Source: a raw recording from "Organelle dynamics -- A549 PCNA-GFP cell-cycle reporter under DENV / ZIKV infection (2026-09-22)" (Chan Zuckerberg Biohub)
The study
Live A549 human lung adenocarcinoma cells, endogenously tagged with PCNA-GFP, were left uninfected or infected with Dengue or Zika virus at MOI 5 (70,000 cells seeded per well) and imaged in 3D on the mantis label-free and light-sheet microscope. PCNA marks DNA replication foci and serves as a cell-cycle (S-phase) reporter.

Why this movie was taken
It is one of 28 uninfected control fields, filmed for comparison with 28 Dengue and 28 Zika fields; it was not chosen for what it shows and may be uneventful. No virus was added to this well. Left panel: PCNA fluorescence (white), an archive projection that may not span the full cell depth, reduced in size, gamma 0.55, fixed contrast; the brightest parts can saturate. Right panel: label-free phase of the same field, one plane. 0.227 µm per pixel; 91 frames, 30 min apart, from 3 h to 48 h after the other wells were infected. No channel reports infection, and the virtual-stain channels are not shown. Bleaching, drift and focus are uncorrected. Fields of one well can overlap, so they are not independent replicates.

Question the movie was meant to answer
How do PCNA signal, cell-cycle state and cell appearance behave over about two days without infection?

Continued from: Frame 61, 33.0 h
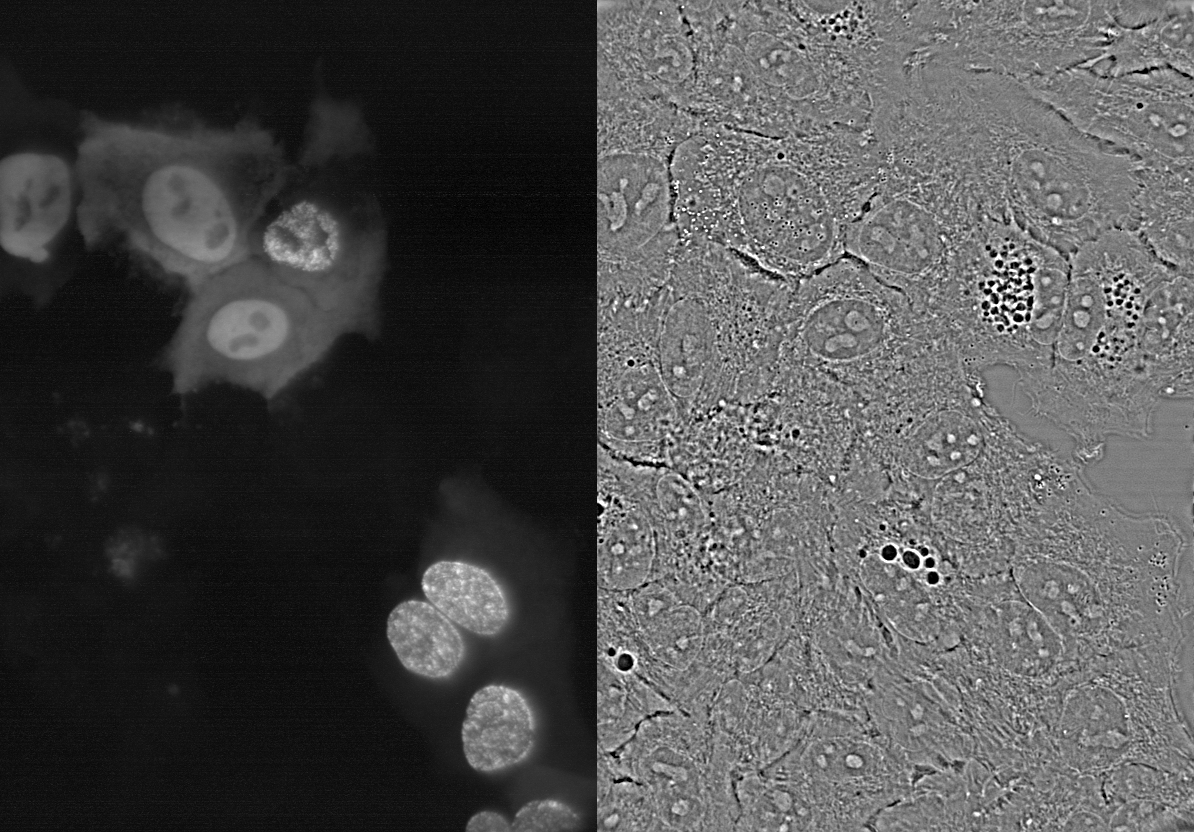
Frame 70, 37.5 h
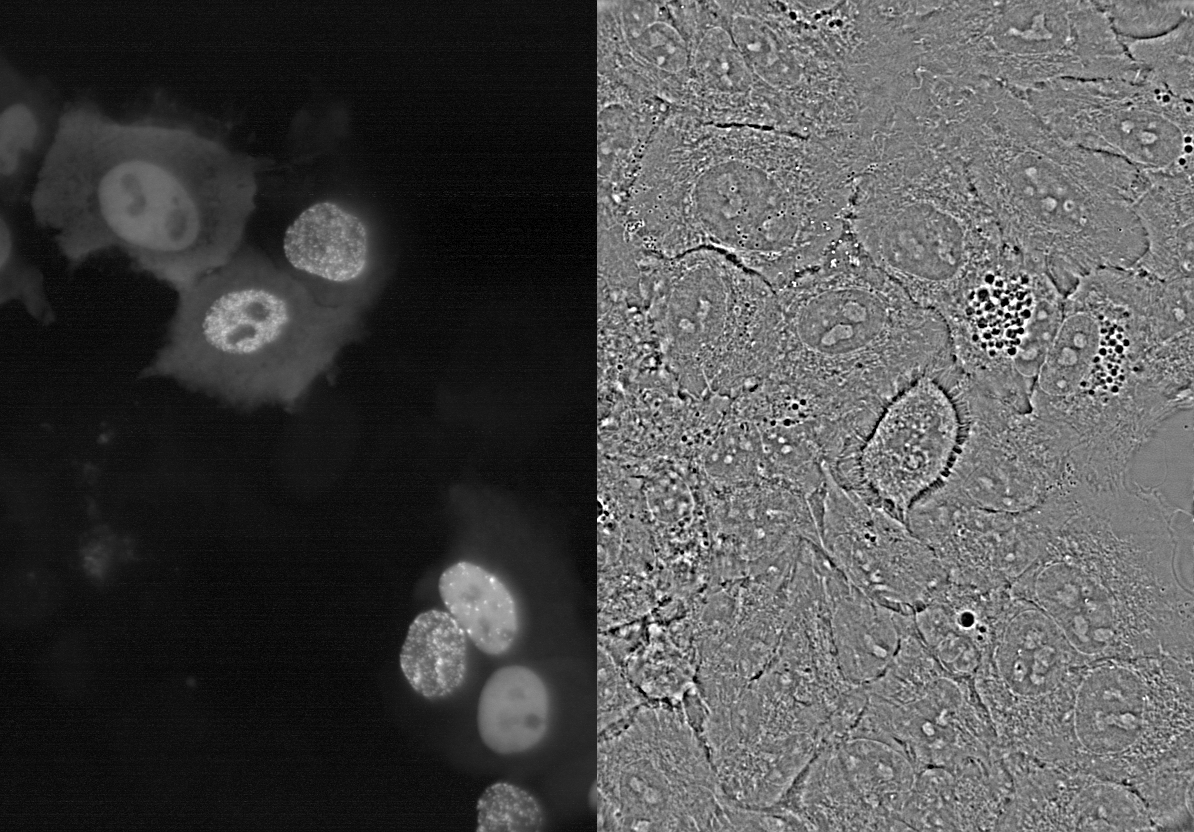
The cells that divided earlier are now separating in S phase. The lowest of the three lower daughters concentrated PCNA into a few large foci by 36 h and was smooth by 36.5 h, ending about 14 h of replication. The right member of the pair above it did the same slightly later, leaving only scattered small spots at 37.5 h, probably its last late-replicating domains. Its partner still has many foci, so cells that started nearly together finish apart.

The upper sister became granular at 35 h and filled with foci by 35.5 h, after a G1 of about 20 h, some 3-4 h behind the lobed sister. The lobed nucleus has rounded and enlarged, with fine, even foci.

The upper-left cell's PCNA was cell-wide at 35 h, and two dim daughters appear by 36 h, confirming a G2 of about 2.5-3 h. The undivided upper cell has remained without foci for 33 h.

Cells without visible PCNA also keep dividing. One beside the closing gap was round at 33.5 h and respreading with blebs at 34 h. A cell with a few large droplets rounded on fibres at 34.5 h and was two bodies by 35 h, each carrying droplets, so mitosis shared them out. Another in the centre is retracted on fibres, probably entering mitosis.

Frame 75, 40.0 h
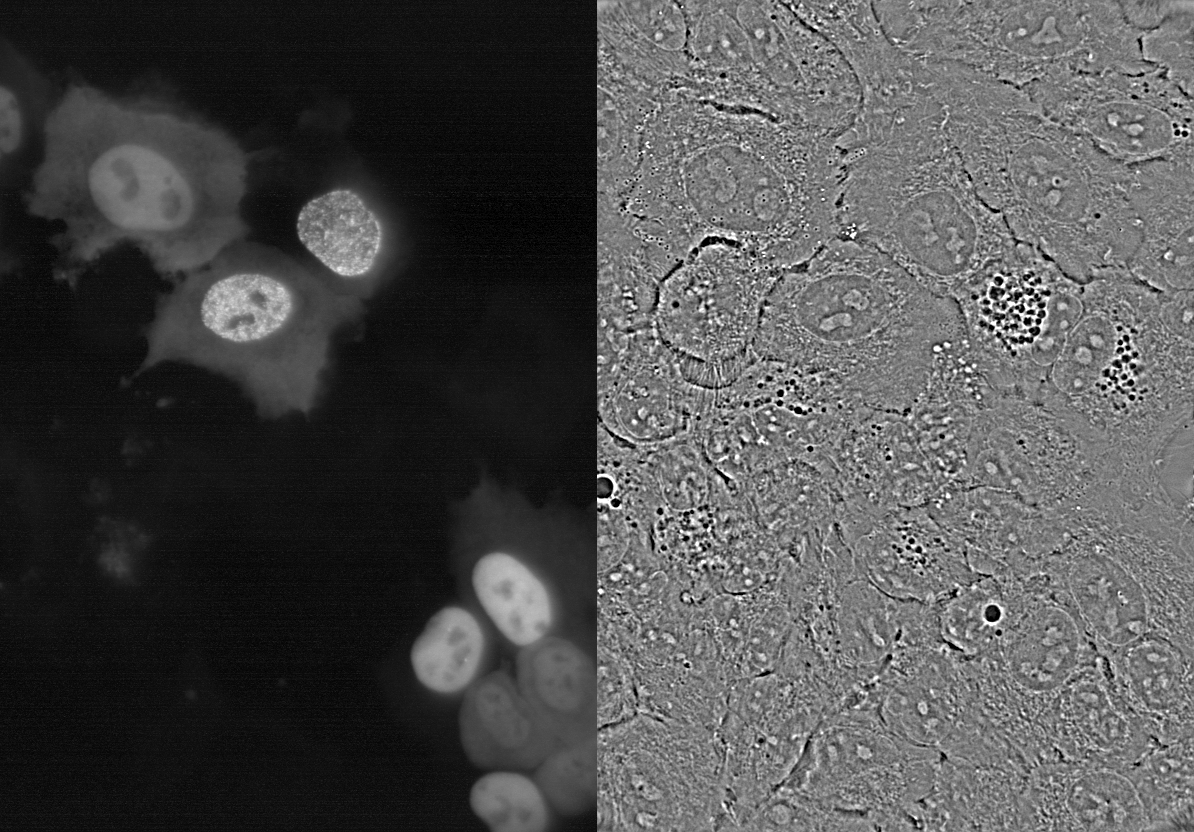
The lower daughters are completing a full cycle. The lowest kept smooth nuclear PCNA through 38 h, then PCNA filled the whole cell at 38.5 h as its nuclear envelope broke down. It was two-lobed by 39 h, and two dim nuclei stand out by 39.5-40 h. Its G2 thus lasted about 2 h, and its whole cycle about 26 h. The right member of the pair lost its last conspicuous foci by 38 h and has not divided. Its partner gathered PCNA into large, bright foci at 39 h, kept a few mostly peripheral spots at 39.5 h and was smooth by 40 h, so it replicated for about 17 h and the last unloading was abrupt. The cell below also finished S phase, with only a few specks left by 39 h.

The upper sisters still replicate; the undivided upper cell has gone 35 h without foci.

The retracted central cell was indeed mitotic: it showed a metaphase-like bar at 38 h and two blebbing bodies at 38.5 h. Despite crowding, another cell has now retracted.

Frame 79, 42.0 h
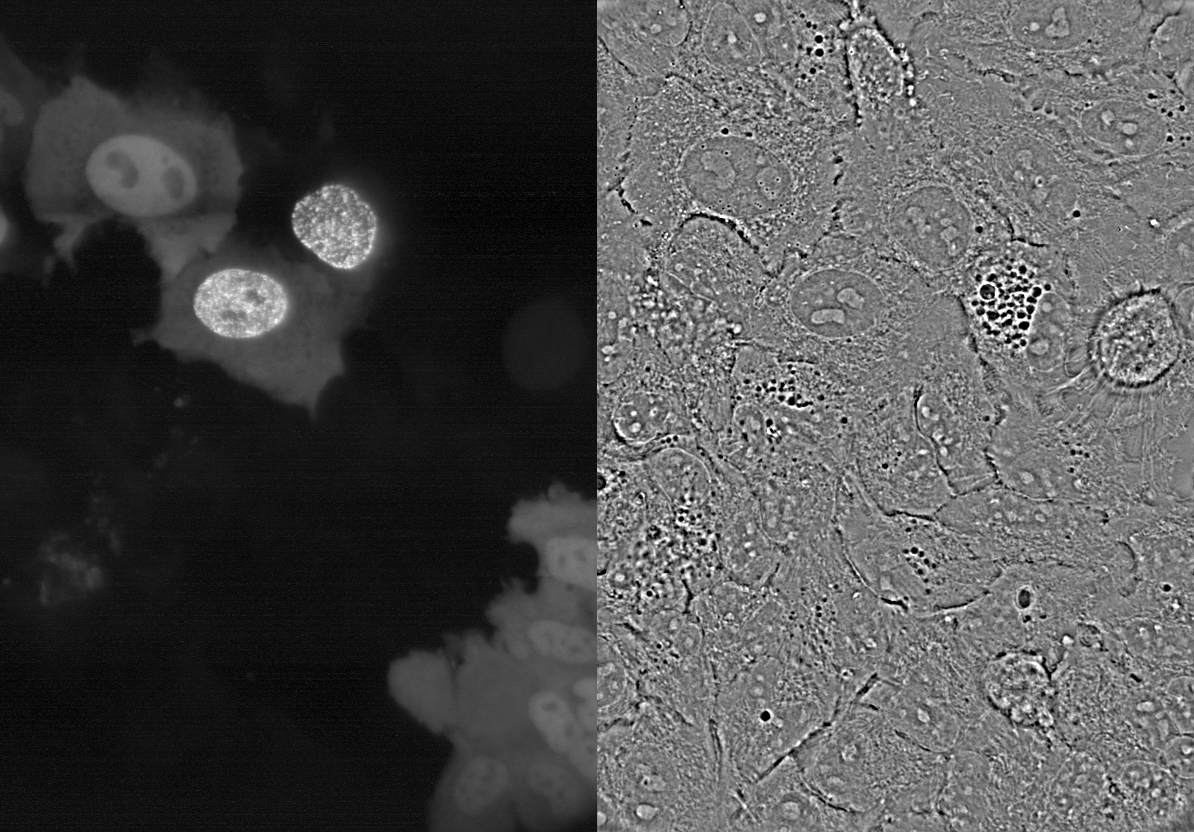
The three lower tagged cells that had just finished replication have now all divided, in sequence. In the cell below the pair, PCNA spread through the cell by 40.5 h as the envelope broke down, and it was two bodies by 41 h. The pair's right member was rounded on retraction fibres with cell-wide PCNA at 41 h and was two blebbing, respreading bodies by 41.5 h. Its partner was round with cell-wide PCNA and a faint metaphase-like bar at 41.5 h, and a cleft separates two bodies at 42 h. The right member's G2 lasted about 3 h and the partner's only about 1-2 h, so mitoses fall half an hour apart despite unequal S phases. Their cycles took about 29 h. By 42 h, PCNA is again concentrating in new nuclei beside the partner, starting sooner than in the upper daughters.

Both upper sisters still replicate; the rounder nucleus's foci are becoming brighter and more discrete, suggesting later S phase. The undivided cell remains without foci at 37 h.

A right-hand cell has rounded on fibres, probably in mitosis. Its cluster of droplets had thinned between 40 and 41.5 h, although one phase plane may miss some. Its faint signal may be low-level PCNA or autofluorescence, concentrated by rounding.

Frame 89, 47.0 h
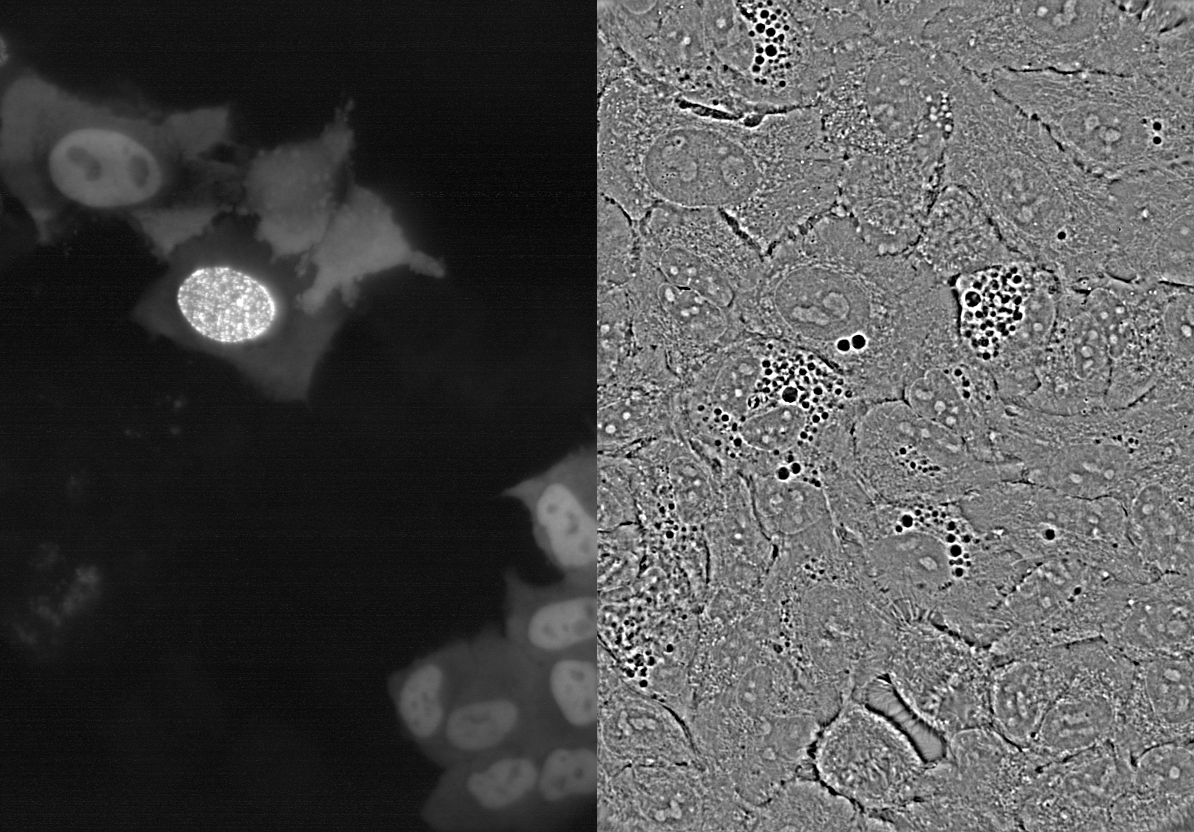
The formerly lobed upper sister has finished replication and divided. Its PCNA gathered into large, bright foci by 43.5-44 h, only scattered spots remained at 44.5 h, and it was essentially smooth by 45 h, giving an S phase of about 13 h. At 46.5 h, after roughly 1.5 h of G2, it was round with cell-wide PCNA and a metaphase-like dark bar. Two respreading daughters appear at 47 h, so envelope breakdown and cleavage took an hour or less. Its cycle lasted about 31-32 h, lengthened mainly by its 17 h G1. Its sister, about 11 h into S phase, now has brighter foci, some edge-lining, so it keeps its lag.

The lower daughters have refilled their nuclei with smooth PCNA, fitting G1, but at unequal speed. One of the partner's daughters stood only about 1.2-1.3 times above its cytoplasm until 44 h and needed until about 46.5 h to reach nearly twofold, while its sister filled faster.

The rounded right-hand cell was two rounded bodies by 42.5 h, so it divided; both were flattening by 43 h and their faint signal faded, supporting concentration by rounding. Droplets, probably lipid, have grown in several cells. Near the bottom, a granular, rounding cell without visible PCNA has pulled away from its neighbour across fibres, probably entering mitosis.

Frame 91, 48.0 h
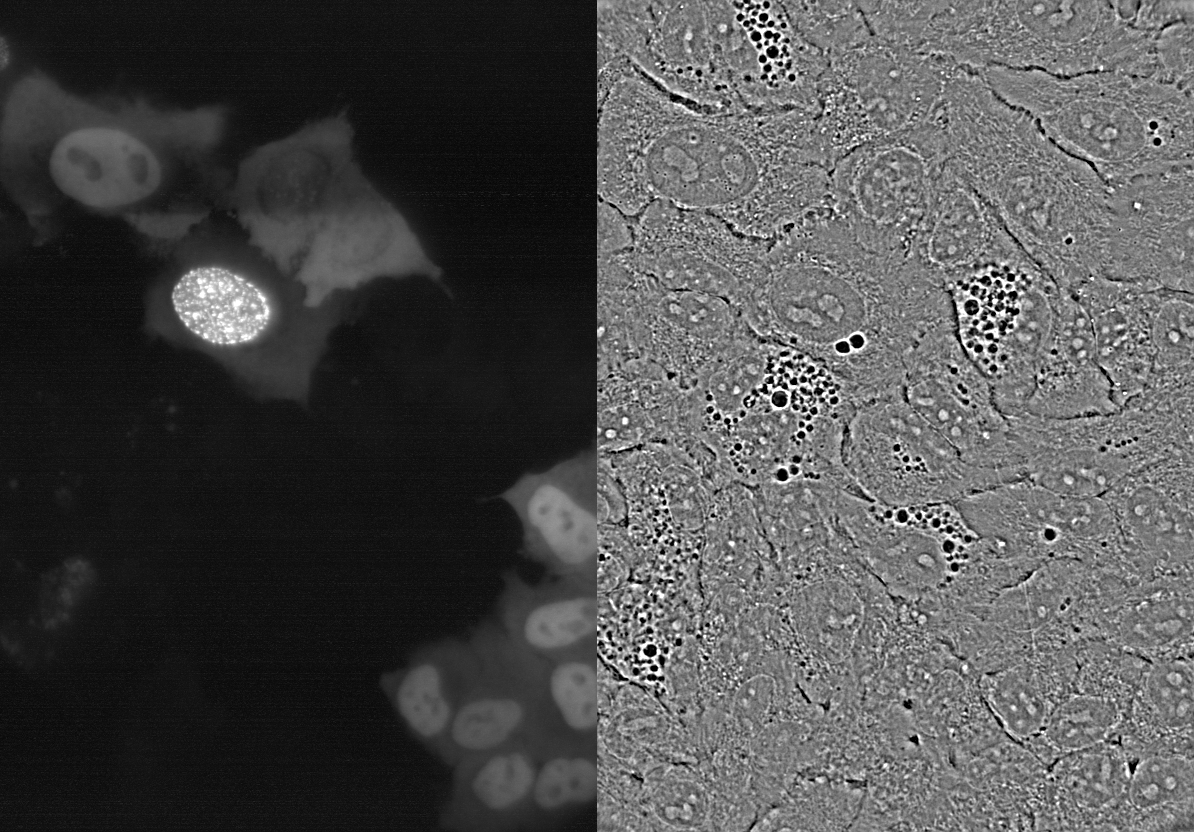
The formerly lobed sister's two daughters have rebuilt nuclei that are not yet concentrating PCNA. Their blebbing edges smoothed and the cells flattened by 47.5-48 h, and phase shows round, granular nuclei, probably with nucleoli still reassembling. PCNA is about level with the cytoplasm in both nuclei, so net import remains low about an hour after cleavage; the upper daughter looks dimmer partly because it lies in a shaded band of the illumination. Their mother also refilled slowly, but so did one of the recent lower daughters, so slow refilling is not peculiar to this lineage.

The other upper sister is 12 h into S phase, and its foci are coarser and more edge-lining, fitting late replication. The lower daughters remain smooth, in apparent G1, and the undivided cell has gone 43 h without foci.

At the bottom, the retracted untagged-looking cell was a blebbing cluster at 47.5 h and flat by 48 h, favouring mitosis, though cleavage was not resolved. Division thus continues in a now nearly confluent, uninfected layer.

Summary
A549 cells replicate their DNA, divide and respread while closing into a layer. PCNA moves between a diffuse nuclear pool and replication foci, as expected when clamps load onto and leave DNA, and spreads through the cell at mitosis. Tagged cells began out of step, with four nuclei replicating at 3 h. Two lower cells entered mitosis at 11.5-12 h and had both split by 12.5 h; one upper cell divided at 14.5-15 h. Three lower daughters entered S phase at 22.5-23 h, about 10 h after division. The upper sisters entered after about 17 and 20 h. S phase lasted about 13-17 h, with foci passing from fine and dense to few, large and edge-lining. Most G2 phases took 1-3 h, one about 4 h. The lower daughters divided again between 38.5 and 42 h and one upper sister by 47 h, giving cycles of about 26-32 h. One upper cell finished replicating by 4.5 h and never divided. Migration and division left a nearly confluent layer by 48 h.

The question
This movie answers the question partly. Without infection, PCNA foci, cell-wide PCNA and mitotic rounding recurred in the expected order, with cells still dividing near 48 h. Foci mark S phase at 3, 29.5 and 40 h; 15.5 h shows daughters with cell-wide PCNA beside smooth nuclei. Cells flattened after mitosis, and I saw no clear death. Smooth PCNA alone cannot separate G1 from G2, so those calls rest on lineage. Only a few lineages carry visible PCNA and nuclei leave the field. In cells without visible PCNA cleavage was seen in some (3.5, 35, 38.5 and 42.5 h) but missed between frames in others. Phase durations are therefore examples, good to about half an hour at each boundary, and virus effects need the infected wells.

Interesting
1. The undivided upper cell kept a smooth nucleus for 43 h after its foci dissolved, while that nucleus grew from about 190 µm² at 10.5 h to about 300 µm² by 25 h without replicating. It may be arrested in G2, or have left the cycle from G2; after DNA damage such exit depends on p53 and p21 [PMC5418196], but nothing here reports damage. The lack of division is clear; the state is uncertain, and nuclear area does not settle DNA content. DNA-content measurement with cyclin B1, p21 and γH2AX staining would distinguish these.

2. Daughter nuclei regained PCNA at very different speeds. The lower daughters of 12.5 h stood 1.5-2.2 times above their cytoplasm within half an hour, whereas the upper daughters of 15 h needed until about 19-20 h to pass 1.5, and the last upper daughters were still level at 48 h. Slow refilling is not confined to the upper lineage: of two lower sisters born at 42 h, one reached 1.5 within half an hour and the other only after about 3 h. Nuclear reassembly, import or cell thickness may differ from cell to cell. Confidence is moderate that rates vary and low on the cause. Imaging every few minutes with lamin and NLS reporters, across many lineages, would test it.

3. Droplets enlarged and multiplied in some cells, mostly without visible PCNA, from about 20 h to 48 h. They are probably stored lipid, perhaps promoted by crowding or medium, though lamellar bodies are possible. Droplet-bearing cells could still divide: one passed droplets to both daughters at 35 h, and another's cluster thinned before it divided at 42-42.5 h. The accumulation is clear; identity and cause are not. Neutral-lipid dye, a lamellar-body marker, and varied density and medium would test this. It also matters as a baseline, because dengue capsid protein accumulates on lipid droplets in infected cells [PMC2760139].

